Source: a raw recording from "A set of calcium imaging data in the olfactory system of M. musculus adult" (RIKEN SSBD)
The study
In vivo two-photon GCaMP imaging of the adult mouse olfactory system (sensory neuron cell bodies, their axon terminals in glomeruli, mitral/tufted cells), comparing activity during nasal airflow and during odors at several dilutions.

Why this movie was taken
It is one of a series of odor recordings. A living, tracheotomized mouse receives fenchone 1:100 (dilution inferred from the file name) under artificial sniffing, one cycle per 0.6 s (inferred). GCaMP3, brighter when calcium rises, is in mitral/tufted cells, here probably their dendrites in glomeruli (inferred). Both panels show the same 509 x 509 µm field, 1.99 µm per pixel. Left: fluorescence, gray. Right: dF/F against the 48-53 s mean: black no change, red +30%, yellow +80%, white +150% or more, blue -25%, cyan -50%. 88 frames, 0.429 s apart, 3-frame running mean, cover 39.9-77.3 s of an 81 s recording. Stimulus times are not recorded; onset near 55 s is inferred from signals in sampled trials of the series. No motion or bleaching correction; single sniffs are not resolved, and flicker or banding may be aliasing.

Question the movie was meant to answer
Does fluorescence change around the odor period, and if so where, when and in which direction?

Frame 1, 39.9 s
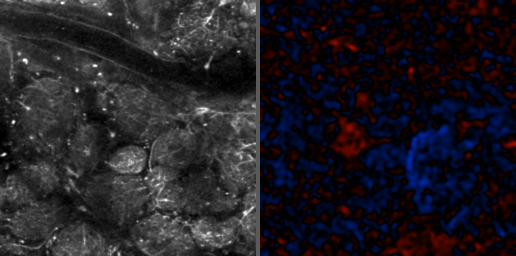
Mitral and tufted cells, the olfactory bulb's output neurons, send apical dendrites into glomeruli, and the rounded, finely fibrous territories here are probably those dendritic tufts carrying GCaMP3. A large blood vessel crosses the field as an unlabelled band. From other work, sensory neurons expressing the same receptor converge on particular glomeruli and release glutamate there, while periglomerular and short-axon cells inhibit within and between glomeruli. Calcium in each tuft therefore reports excitation after local inhibition, and an odor can raise or lower it. Airflow alone also makes sensory neurons fire and helps set a glomerulus-specific level of basal activity [PMC13116878], so artificial sniffing may drive rhythmic activity without odor. Fenchone will test how an odor input acts on top of that drive.

The bulb is now probably in its airflow-only state, about 15 s before the inferred onset. Most tufts sit near their later baseline, but not all: one glomerulus and the thick process curving along its edge, probably a dendrite, are roughly 5-15% dimmer than at 48-53 s, while an oval glomerulus on the other side of the small, bright one is about 8% brighter. These differences follow glomerular outlines, so they probably reflect activity. This opening frame appears to average fewer exposures than the rest, however, so a tuft caught at one phase of a sniff can look lowered without any slow change. Resting brightness alone cannot rank activity, since GCaMP3 expression and dendrite density also differ.

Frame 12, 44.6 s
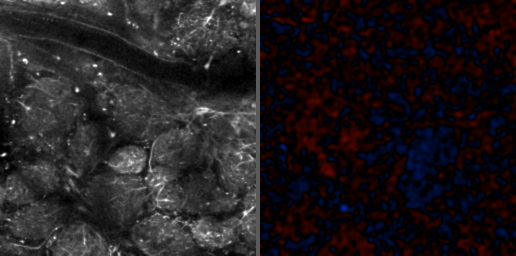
The output neurons stay near baseline in what is probably still airflow alone, with no sustained response in any glomerulus. The glomerulus beside the curved dendrite returns close to baseline within about a second of the start, then flutters by only 2-4%, dipping near 41.6, 43.3 and 44.6 s and recovering near 42.5 and 43.8 s. The process along its edge joins some of these dips, as does the small bright glomerulus next to it, which peaks at the same moments.

The spacing is close to the roughly 1.5 s false rhythm that a 0.6 s sniff would produce at this frame rate. These tufts may therefore be following airflow-driven input together, although a few weak dips are thin evidence and pulsatile tissue movement could look similar. The oval glomerulus on the far side shows no such flutter and fades unevenly toward baseline. Any odor effect must outlast and exceed these fluctuations.

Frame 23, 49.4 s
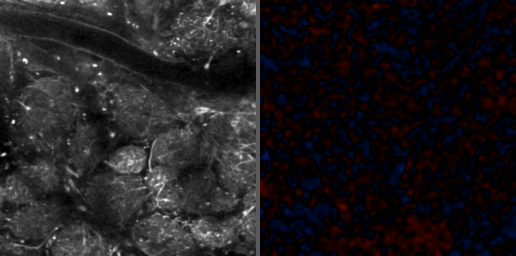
The output neurons are still fluctuating around baseline, probably under airflow alone, and no tuft holds a rise or fall. The glomerulus beside the curved dendrite dims weakly near 46.3 and 47.6 s, with recoveries at 46.8 and 48.5 s. The small bright glomerulus and the tuft at the dendrite's base rise with it at 45.5, 46.8 and 48.5 s. The spacing keeps to the false rhythm expected of a 0.6 s sniff, and the neighbours share its phase, which strengthens the idea that one airflow-driven input paces all three.

By 49.4 s one tuft at the lower edge is weakly brighter while a neighbouring one is dimmer, so activity is not shifting uniformly. Paired gain and loss along the curved dendrite, however, suggest slight movement. The quieter final second is expected too, because it lies within the reference window.

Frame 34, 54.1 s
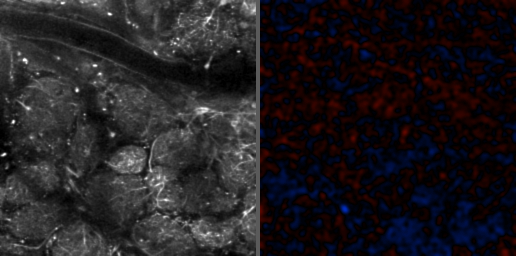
The output neurons still show no sustained response, so this remains probably airflow alone. The small bright tuft and the one beside the curved dendrite brighten weakly together at 49.8-50.2 s, dim together at 51.1 s, and rise together again near 51.5 and 53.2 s. The middle beat is small, but the roughly 1.5 s spacing holds, as expected if a regular sniff paces both.

Many tufts share these swings, pointing to a common influence rather than odor-selective receptors. The flutter fills some glomeruli and is almost absent from others, including the large tuft beneath the small bright one. That fits airflow-driven input reaching particular glomeruli better than pulsatile tissue movement, which should not respect their outlines. By 54.1 s tufts nearer the vessel are slightly brighter while several at the lower edge are dimmer; because they are scanned at different moments of a sniff, this need not mean opposing activity.

One tiny spot between lower glomeruli, about 10% brighter at 49.4 s, is about 10% dimmer from 51.9 s. A small process may have ended a spontaneous calcium rise, or shifted out of focus.

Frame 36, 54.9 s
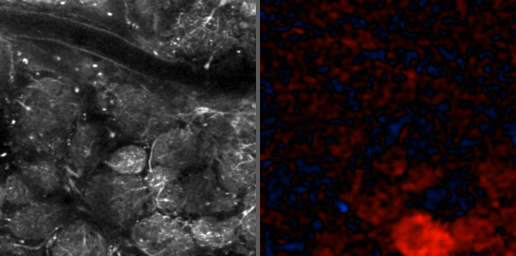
The output neurons have probably begun to respond to fenchone. One glomerulus at the lower edge jumps from slightly below or near baseline at 54.1 and 54.5 s to roughly 30% above it at 54.9 s, far beyond the earlier fluctuations. Its neighbour along that edge rises less, and tufts around the branching dendrite and at the adjacent side of the field rise weakly. Because the rise fills glomerular territories, it probably reflects glutamate from odor-activated sensory neurons depolarizing many dendrites of each tuft, rather than one process or a tissue shift.

The glomerulus enclosed by these tufts stays slightly dim, as it already was, so it shows unequal recruitment but not new inhibition. If scanning runs from the vessel toward the lower edge, an abrupt onset would appear there first, so quiet tufts nearer the vessel may simply have been sampled too early. Frame averaging also makes this first rise look earlier and smaller.

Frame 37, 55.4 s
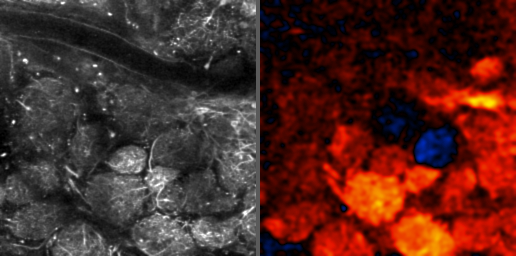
Fenchone, if the inferred onset is right, now drives the output neurons in opposite directions. Excitation has spread from the first tuft to many others within one frame. That tuft and the large one below the small bright glomerulus reach roughly 50% above baseline, and a fibrous band near the vessel, probably overlapping dendrites, rises further. The tuft enclosed by the early responders has lost its slight dimming and now rises weakly in parts.

The glomerulus beside the curved dendrite instead falls about 10% below baseline, more deeply and uniformly than in its earlier dips. Because the whole tuft falls while its neighbours brighten, movement is unlikely. Its ongoing activity has probably been suppressed, either by periglomerular or short-axon cells recruited by excited glomeruli or by reduced sensory input. In other work, suppressed calcium in these cells nearly always came with reduced glutamate release onto them [PMC8059884], so loss of input is at least as likely. Scattered light from the neighbours may hide some of the fall.

Tufts at similar scan heights on the opposite side respond far less, so scan timing cannot explain that selectivity.

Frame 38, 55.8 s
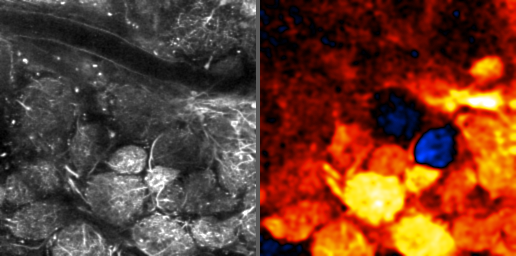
Fenchone's presumed effect is strengthening in both directions. The large tuft below the small bright glomerulus doubles its baseline fluorescence, the lower-edge tuft that responded first rises roughly 90%, and the fibrous band near the vessel reaches about 150%. Two short, thick processes running up to the large tuft brighten with it. They are probably apical dendrites of its output neurons, carrying the depolarization beyond the glomerulus. The curved dendrite likewise brightens by about 40%, together with the tuft at its base into which it runs, while the tuft it borders darkens.

That bordering tuft falls to about 15% below baseline. A second, dim glomerulus between it and the vessel dips more faintly, by about 4% on average. Both deepen as their neighbours brighten, so scattered light is not causing the loss. They probably stop refilling calcium as ongoing firing drops and existing calcium is cleared; inhibition between glomeruli and reduced sensory input would both do this.

The three-frame mean can stretch a sudden step over this interval, so the climb need not reflect slow recruitment.

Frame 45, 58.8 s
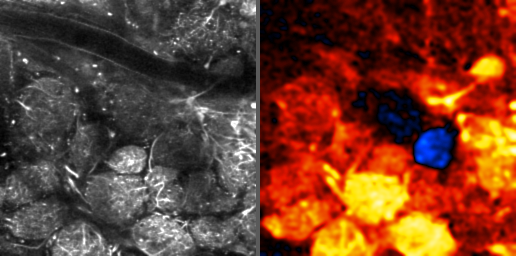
Excitation now separates into brief and sustained responses, so glomeruli differ in how long fenchone drives them as well as in direction. The large tuft peaks at 56.2-56.7 s, near 150% in its core, then eases to about 90%. The tuft at the base of the curved dendrite stays strongly raised only until about 56.7 s and is near 25% by 58.8 s; the dendrite itself peaks near 60% and fades with it, so it probably belongs to that tuft's output neurons. Most of the fibrous band also collapses between 57.1 and 58.0 s, leaving a lit process running to a small oval tuft by the vessel that stays high. The band therefore probably mixed dendrites from different output neurons. Receptor adaptation or delayed feedback inhibition could end the brief responses.

Other tufts are slower: the large glomerulus on the side away from the branching dendrite climbs to about 25-30% by 57.1 s and holds, perhaps through weaker sensory drive, and the glomerulus across the vessel creeps up to about 12%.

Suppression beside the curved dendrite persists although its transient neighbour has faded, so that neighbour alone is unlikely to sustain it. The second suppressed glomerulus becomes patchier, suggesting partial recovery.

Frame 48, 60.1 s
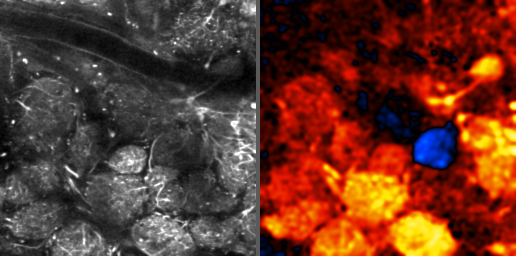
The output neurons are still responding to what is probably fenchone, but excitation is waning at different rates in different glomeruli. The large tuft eases from about 90% above baseline to roughly 65-70%, and the lower-edge glomerulus beside it falls to perhaps 55%, while the first responder stays near 85%. The oval tuft by the vessel and its process also hold much of their rise. Such uneven decline argues against bleaching and suits receptor-specific adaptation or local feedback inhibition. The enclosed glomerulus's weak rise fades further, although it may partly be scattered light from the neighbours.

Suppression beside the curved dendrite does not weaken with this excitation, staying near 20% below baseline. Most ongoing firing may already have been silenced, leaving calcium little room to fall further or to track weaker inhibition; a sustained loss of sensory input would look similar. The second suppressed glomerulus nears baseline by 59.7 s and is barely below it at 60.1 s, a difference no larger than its ordinary fluctuations.

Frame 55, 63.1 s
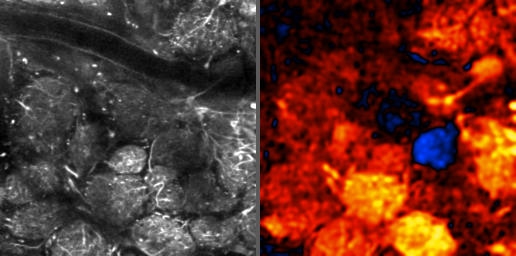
A new group of output neurons joins in while most responses wane. Across the vessel, the large fibrous glomerulus had crept up to about 15% since the presumed onset; from about 62.2 s it steepens, reaching roughly 25% overall and 35% in its brighter part by 63.1 s, its branching dendrites brightening with it. This late step, about 7 s after the onset, probably reflects slow sensory recruitment, gradual release from inhibition, or a rebound if fenchone has ended, which is unknown here. The same glomerulus also rises during fenchone in two companion trials, late and stepwise in one and gradually in the other, so it is not a chance event. Dark slivers along the nearby vessel wall mark a sideways shift of less than 1 µm, and a focus shift may still add to the rise.

The oval tuft by the vessel falls from about 75% to 55%, the large tuft and lower-edge glomerulus also ease, and the first responder slips only to about 75%, so fading remains glomerulus-specific.

Suppression beside the curved dendrite holds. The second suppressed glomerulus dims slightly, by about 3%, at 60.5-61.4 s before becoming patchy again, so any suppression left there is faint.

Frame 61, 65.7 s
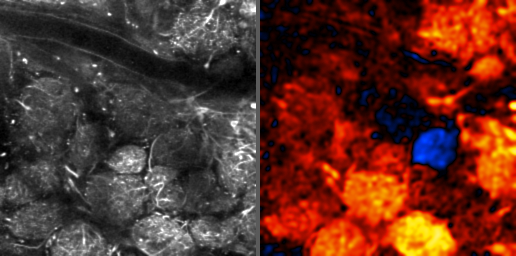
The output neurons are still excited, but most tufts relax gradually rather than switching off together. The large tuft slips from roughly 60% above baseline to 50%, along with its two short dendrites. The oval tuft by the vessel and the weakly driven glomeruli on the side away from the branching dendrite fade too. GCaMP3 usually loses most of its signal within about a second once calcium falls, so this slow slide suggests weakening but continuing drive, from lingering fenchone or prolonged network activity. No shared drop marks the odor's end.

The first responder stays near 75%. The late glomerulus across the vessel fills in more evenly, peaks near 40% at 64.4-64.8 s, with its brighter part above 50%, and then eases slightly, so its rise is not a brief rebound; the persisting slivers along the vessel wall still leave a focus contribution possible.

Suppression beside the curved dendrite is almost unchanged, near 18% below baseline. The second suppressed glomerulus lies within 1-2% of its airflow-only level throughout, no further than it wandered before the odor, so continuing suppression there is unproven.

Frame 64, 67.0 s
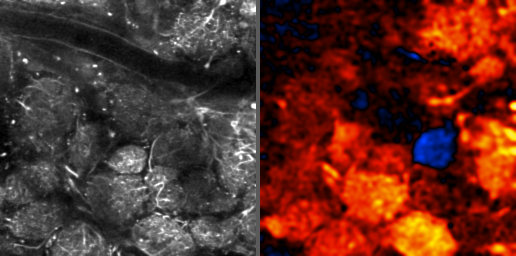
The output neurons keep relaxing, and the first responder now joins the decline, slipping from about 75% above baseline to roughly 60%. The lower-edge glomerulus beneath the large tuft drops from about 45% to 30%. The large tuft and its two short dendrites instead nearly hold, near 45-50%, while the oval glomerulus beside the small bright one brightens from about 20% to 30% by 66.6 s and fills in more evenly. This mixture still argues against a single, sharp loss of odor drive. The holding tufts may receive steadier sensory input or be losing local inhibition, although the oval glomerulus's rise is small and could be one swing of the sniff rhythm.

Suppression beside the curved dendrite persists but looks slightly shallower, about 15% below baseline. That tuft's roughly 1.5 s flutter, the probable sniff rhythm, has run at about half its earlier size during the suppression, whereas the first responder's has more than doubled. The suppressed tuft has therefore probably lost airflow-paced activity, not just a steady background. The second suppressed glomerulus shrinks to scattered patches no deeper than noise.

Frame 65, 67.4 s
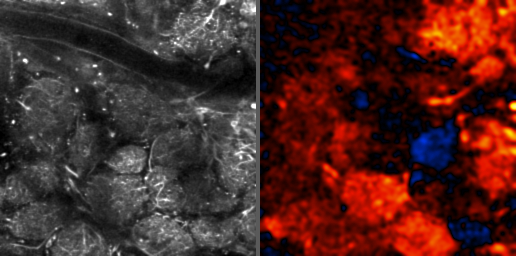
Many excited output neurons now lose calcium together, the first widely shared drop since the presumed fenchone onset. Within one frame the first responder falls from about 60% above baseline to about 33%, and the large tuft from 45% to roughly 30%, its two short dendrites fading with it. The small bright glomerulus returns nearly to baseline, and the oval one beside it loses its recent gain. A lower-edge glomerulus on the first responder's other side even dips below baseline.

Fenchone may have just ended, withdrawing sensory drive; excitation starts to collapse within a frame of this time in two companion trials too, so the drop follows the stimulus schedule rather than a chance burst of shared inhibition or a missed sniff. Tufts near and across the vessel change much less; if they are scanned earlier, an abrupt loss would reach them a frame later, mirroring the onset. The tuft at the curved dendrite's base also slips just below baseline, starting as a dim patch, and the dendrite dims with it. The suppressed tuft remains about 11% below baseline, so recovery there has at most begun.

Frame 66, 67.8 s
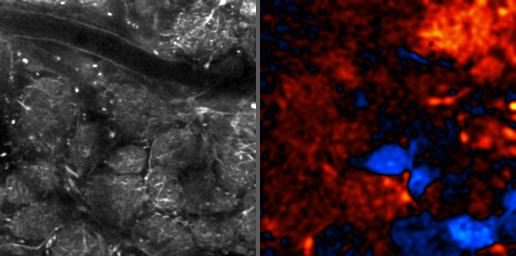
The output neurons now switch state: probably fenchone has ended, excitation collapses and the suppressed glomerulus recovers. The first responder falls from about 33% above baseline to slightly below it. Its dim lower-edge neighbour, the small bright glomerulus and the tuft at the curved dendrite's base drop to about 20-25% below, each filling a glomerular outline.

The tuft beside the curved dendrite returns nearly to baseline as most neighbours lose drive. Release from inhibition between glomeruli would do this, and so would restored sensory input if fenchone had been blocking receptors or transmitter release there. Its recovery argues against a missed sniff or uniform inhibition. The undershoots may reflect lingering local inhibition or fatigued sensory neurons. The curved dendrite's lower stretch dims with the base tuft, as it had brightened with it at the onset, so it probably belongs to that glomerulus.

The oval tuft by the vessel fades, but the late glomerulus across it holds near 35%, too persistent for scan delay alone.

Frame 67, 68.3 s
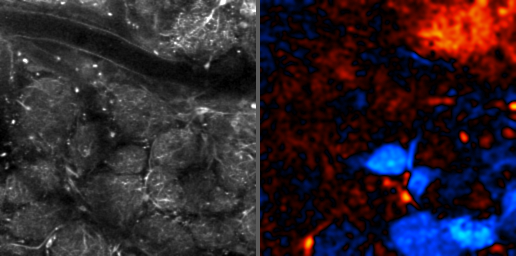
The output neurons complete the switch: excitation has nearly gone, and several glomeruli sink below their airflow-only level. The first responder goes from slightly below baseline to about 23% below, its dim lower-edge neighbour and the small bright glomerulus reach about 35%, and the base tuft nears 30%. Falling this far requires ongoing activity to lose, so the baseline drive in these tufts has probably been interrupted. The large tuft, among the most strongly excited, returns only to near baseline. It had almost no sniff-like flutter before the odor, whereas the sinking tufts had the most: across the field, undershoot follows earlier flutter, not earlier excitation. Lingering inhibition or sensory fatigue may therefore act widely but show only where airflow was already driving calcium. The three-frame mean may make an abrupt fall look progressive.

The formerly suppressed tuft now sits weakly above baseline, so its drive is restored. The curved dendrite dims sharply with the base tuft. A fine process between the base tuft and the large one does the reverse, rising from about 40% to 50%; juxtaglomerular cells can fire at odor offset [PMC3578271], and this may be a related output-neuron response.

The late glomerulus across the vessel holds near 35%, apparently outlasting the shared shutdown.

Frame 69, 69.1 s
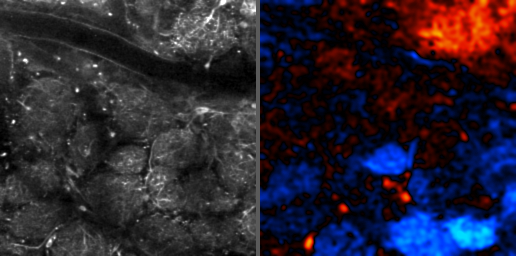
The output neurons begin leaving the post-excitation undershoot, each glomerulus at its own pace. The tuft at the curved dendrite's base recovers from nearly 30% below its airflow-only level to about 12%, and the small bright glomerulus regains a third of its loss, whereas the first responder and its dim lower-edge neighbour stay about 30% and 40% below. A uniform loss of airflow drive would not separate them this way; local inhibition or sensory fatigue that wears off at different rates fits better. Glomeruli on both sides of the field are also lowered by about 10-15%, several times their earlier fluctuations, so the undershoot reaches weaker tufts too.

The curved dendrite's dim stretch also lightens, lagging the base tuft slightly, as it did when their excitation faded. The fine process beside the large tuft starts to lose its brief rise. A second small process, at the large tuft's lower border, instead climbs from near baseline to about 30%, perhaps a slower response to the odor's end.

The formerly suppressed tuft stays just above baseline. The late glomerulus across the vessel still holds near 35%, so its activity or calcium no longer follows the shared shutdown.

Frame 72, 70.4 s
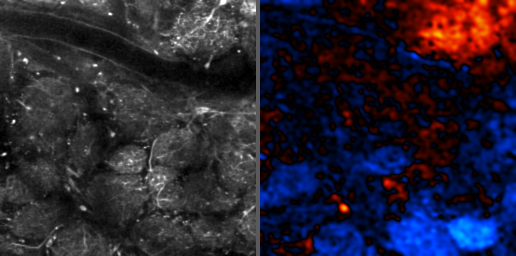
The output neurons continue to leave the undershoot. The small bright glomerulus regains about half its loss between 69.1 and 69.6 s, reaching roughly 12% below its airflow-only level, then nearly stalls. The base tuft is fully back at baseline, while the first responder moves only to about 24% below and its dim lower-edge neighbour to about 33% below. Inhibition or sensory fatigue is probably lifting at a different pace in each glomerulus.

The curved dendrite's dim stretch shrinks to about 7% at 69.6 s and is nearly gone by 70.4 s, recovering in the same second as the base tuft it joins.

The formerly suppressed tuft fills in weakly above baseline at 69.6 s and is patchier by 70.4 s, a swing the size of its usual sniff rhythm, so any rebound is still slight. The small process at the large tuft's lower border keeps climbing, to about 50%, while the fine process nearer the base tuft has lost its rise; if both respond to the odor's end, they do so on different timescales. The late glomerulus across the vessel holds near 34%, leaving prolonged activity or a focus shift as open explanations.

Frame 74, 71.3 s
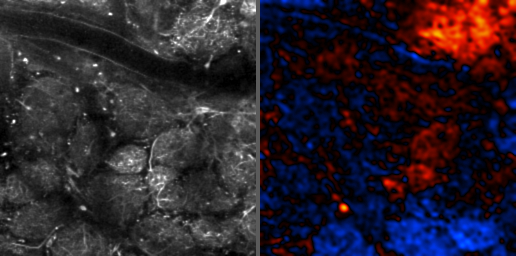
The output neurons are moving from recovery into a weak rebound in two adjoining glomeruli. The formerly suppressed tuft, patchy at 70.4 s, fills to its outline by 70.9 s and sits about 9% above its airflow-only level at 71.3 s. The base tuft of the curved dendrite rises with it, from near baseline to roughly 12%, its brightest part reaching 20%. The crest at 71.3 s coincides with a beat of the sniff rhythm, and overlapping three-frame means make these frames less independent, but both tufts are drifting upward beneath the beat.

Fenchone had affected these two tufts in opposite ways, so their joint rise is not simply release from odor-evoked suppression. They shared the sniff rhythm before the odor, which makes a common gain in airflow-driven input or a local drop in inhibition more likely, with a small focus shift possible.

The small bright glomerulus recovers to baseline. The deepest lower-edge tuft climbs quickly to about 18% below, level with the first responder at about 16%. The small process at the large tuft's lower border stays near 55%, and the late glomerulus across the vessel remains near 34%.

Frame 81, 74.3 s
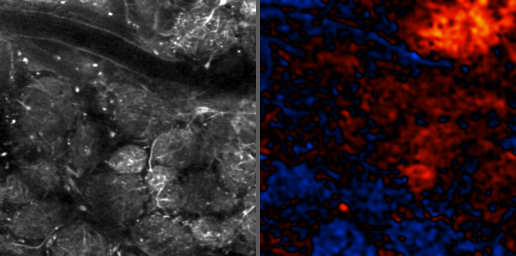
The output neurons are still returning toward their airflow-only state, with the remaining deficits along the lower edge easing. The deepest tuft there climbs from about 18% below baseline to within 3% by 72.6 s, overtaking the first responder, which is still 10-13% below until 73.9 s and then lightens. Inhibition or sensory fatigue therefore does not last longest where the undershoot was deepest.

The tuft at the curved dendrite's base holds near 12-20% above baseline, while the formerly suppressed one swings between about 4% and 10%, with crests near 72.6 and 74.3 s that fit the sniff rhythm. Its airflow-paced activity has thus regained its earlier size. From 72.6 to 73.9 s the curved dendrite stands out as a raised line continuous with the base tuft, again as expected if it belongs there.

A small patch of dendrites at the large tuft's edge stays about 20% raised until 73.0 s, then fades to baseline. The small process at that tuft's lower border peaks near 65% at 72.6 s and falls by more than half by 74.3 s. These residual signals last several seconds beyond the shutdown, too long for calcium clearance alone, and suggest continued local firing. The late glomerulus across the vessel remains near 35%.

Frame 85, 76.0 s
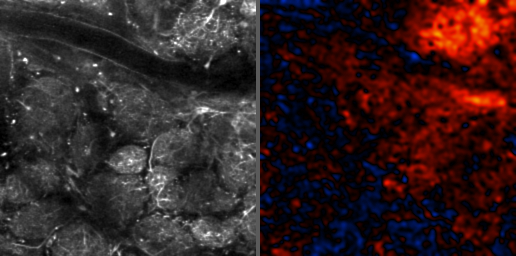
Some output-neuron dendrites become active again although fenchone has probably been off for about 8 s. The fibrous band near the vessel climbs steadily from about 13% above its airflow-only level to roughly 40%, 50% in its brightest part, with no matching loss alongside it. Sideways movement is therefore unlikely, but a focus shift remains possible because tissue around the branching dendrite also brightens weakly. The same band brightens late in two companion fenchone trials, within about 2 s of this time, so an unrelated spontaneous burst is unlikely. Gradual release from inhibition or a delayed rebound fits better than another odor input, since the other strong fenchone responders do not rejoin.

The patch of dendrites at the large tuft's edge also brightens again from 75.2 s, to about 18%, so its fading a second earlier was a pause rather than the end of its activity. The base tuft eases to about 10% above baseline, while the lower-edge deficits shrink to within a few percent, as expected if inhibition or sensory fatigue is wearing off. The late glomerulus across the vessel still holds near 33%.

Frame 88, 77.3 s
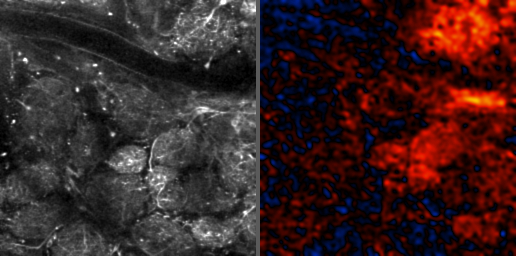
The output neurons end close to their airflow-only state, with a last shared upswing in the tufts that follow the sniff. Between 76.9 and 77.3 s the formerly suppressed tuft and the base tuft jump from about 10% to 20% above baseline, the small bright glomerulus from about 6% to 16%, and one lower-edge tuft from 4% to 11%. The large tuft below does not join.

These same tufts rose and fell together before the odor, and the large tuft, which stays out, had almost no such flutter. The jump is therefore probably one beat of their shared airflow-driven input rather than a new fenchone response. The final frame appears to average fewer exposures, so a beat looks larger here than in earlier frames, and one frame cannot show a lasting gain. A steady component of about 10% in the formerly suppressed and base tufts does predate it. Because the rises fill glomeruli, movement cannot easily explain them, although a dim line beside the raised edge of the curved dendrite suggests a slight shift there.

The band near the vessel edges up to about 50%, and the late glomerulus stays near 33%, so the bulb has not fully returned to its earlier state. The movie ends here.

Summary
Mitral and tufted cells extend dendritic tufts into glomeruli, where sensory input and local inhibition jointly set the calcium that GCaMP3 reports. From 39.9 to 54.5 s, probably under airflow alone, some tufts fluttered together by a few percent every 1.5 s, the false rhythm expected from a 0.6 s sniff, while others did not. At 54.9-55.8 s, the inferred start of fenchone, many glomeruli were excited, some roughly doubling their fluorescence, while the tuft beside the curved dendrite fell, reaching about 20% below baseline by 56.7 s, and a second dimmed faintly.

Some excitation faded within about 2-3 s, but other tufts stayed active for about 12 s, weakening at different rates. A glomerulus across the vessel crept up from the onset and stepped up from about 62 s to near 40%. At 67.4-68.3 s most excitation collapsed, probably because the odor ended. The suppressed tuft recovered, several excited ones sank about 15-40% below baseline, and a few small processes brightened. The deficits eased over the next 4-8 s. By 77.3 s the late glomerulus remained near 33%.

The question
Yes, fluorescence changes around the presumed odor period, in both directions and by glomerulus. The onset at 54.9-55.8 s shows widespread excitation, with suppression beside the curved dendrite clear at 55.4 s and still present at 65.7 s. The coordinated reversal at 67.4-68.3 s and undershoots at 69.1 s show a third phase, unlike the weak fluctuations before 54.5 s.

The movie answers where, when and in which direction clearly for the strong responses. Two companion fenchone trials repeat the onset, suppression, shutdown and undershoots within a frame or so, so these follow the stimulus schedule. Whether fenchone itself is the cause is only partly answered: stimulus times are unrecorded and there is no blank. Possible focus shift also leaves the late glomerulus and small changes uncertain.

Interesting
1. The suppressed tuft's sniff-like flutter halved during the odor and returned afterwards, in all three trials, so it probably lost airflow-paced activity. Inhibition between glomeruli could do this, but in other work suppressed mitral/tufted calcium nearly always came with reduced glutamate input [PMC8059884]. I am confident of the suppression, not its cause. Image sensory terminals in the same glomerulus, then block GABA receptors locally; suppression in the terminals would need separate tests of presynaptic inhibition and receptor antagonism.

2. Undershoot followed each tuft's flutter before the odor, not its excitation: the large tuft, with almost no flutter, returned only to near baseline, whereas a weakly excited but fluttering lower-edge tuft fell about 40% below. Inhibition or sensory fatigue may be widespread but visible only where airflow already drives activity, in line with a glomerulus-specific basal map partly driven by airflow [PMC13116878]. I am fairly confident of the relation. Vary odor duration and concentration, and stop airflow to measure each tuft's ongoing drive.

3. The late glomerulus outlasted the shutdown by at least 9 s. Its rise recurs in the companion trials, and sideways movement stayed below about 1 µm, so it is not chance or lateral drift; persistent network activity or an odor-linked focus change remain. Repeat with blanks, a calcium-independent reference fluorophore and longer recording.

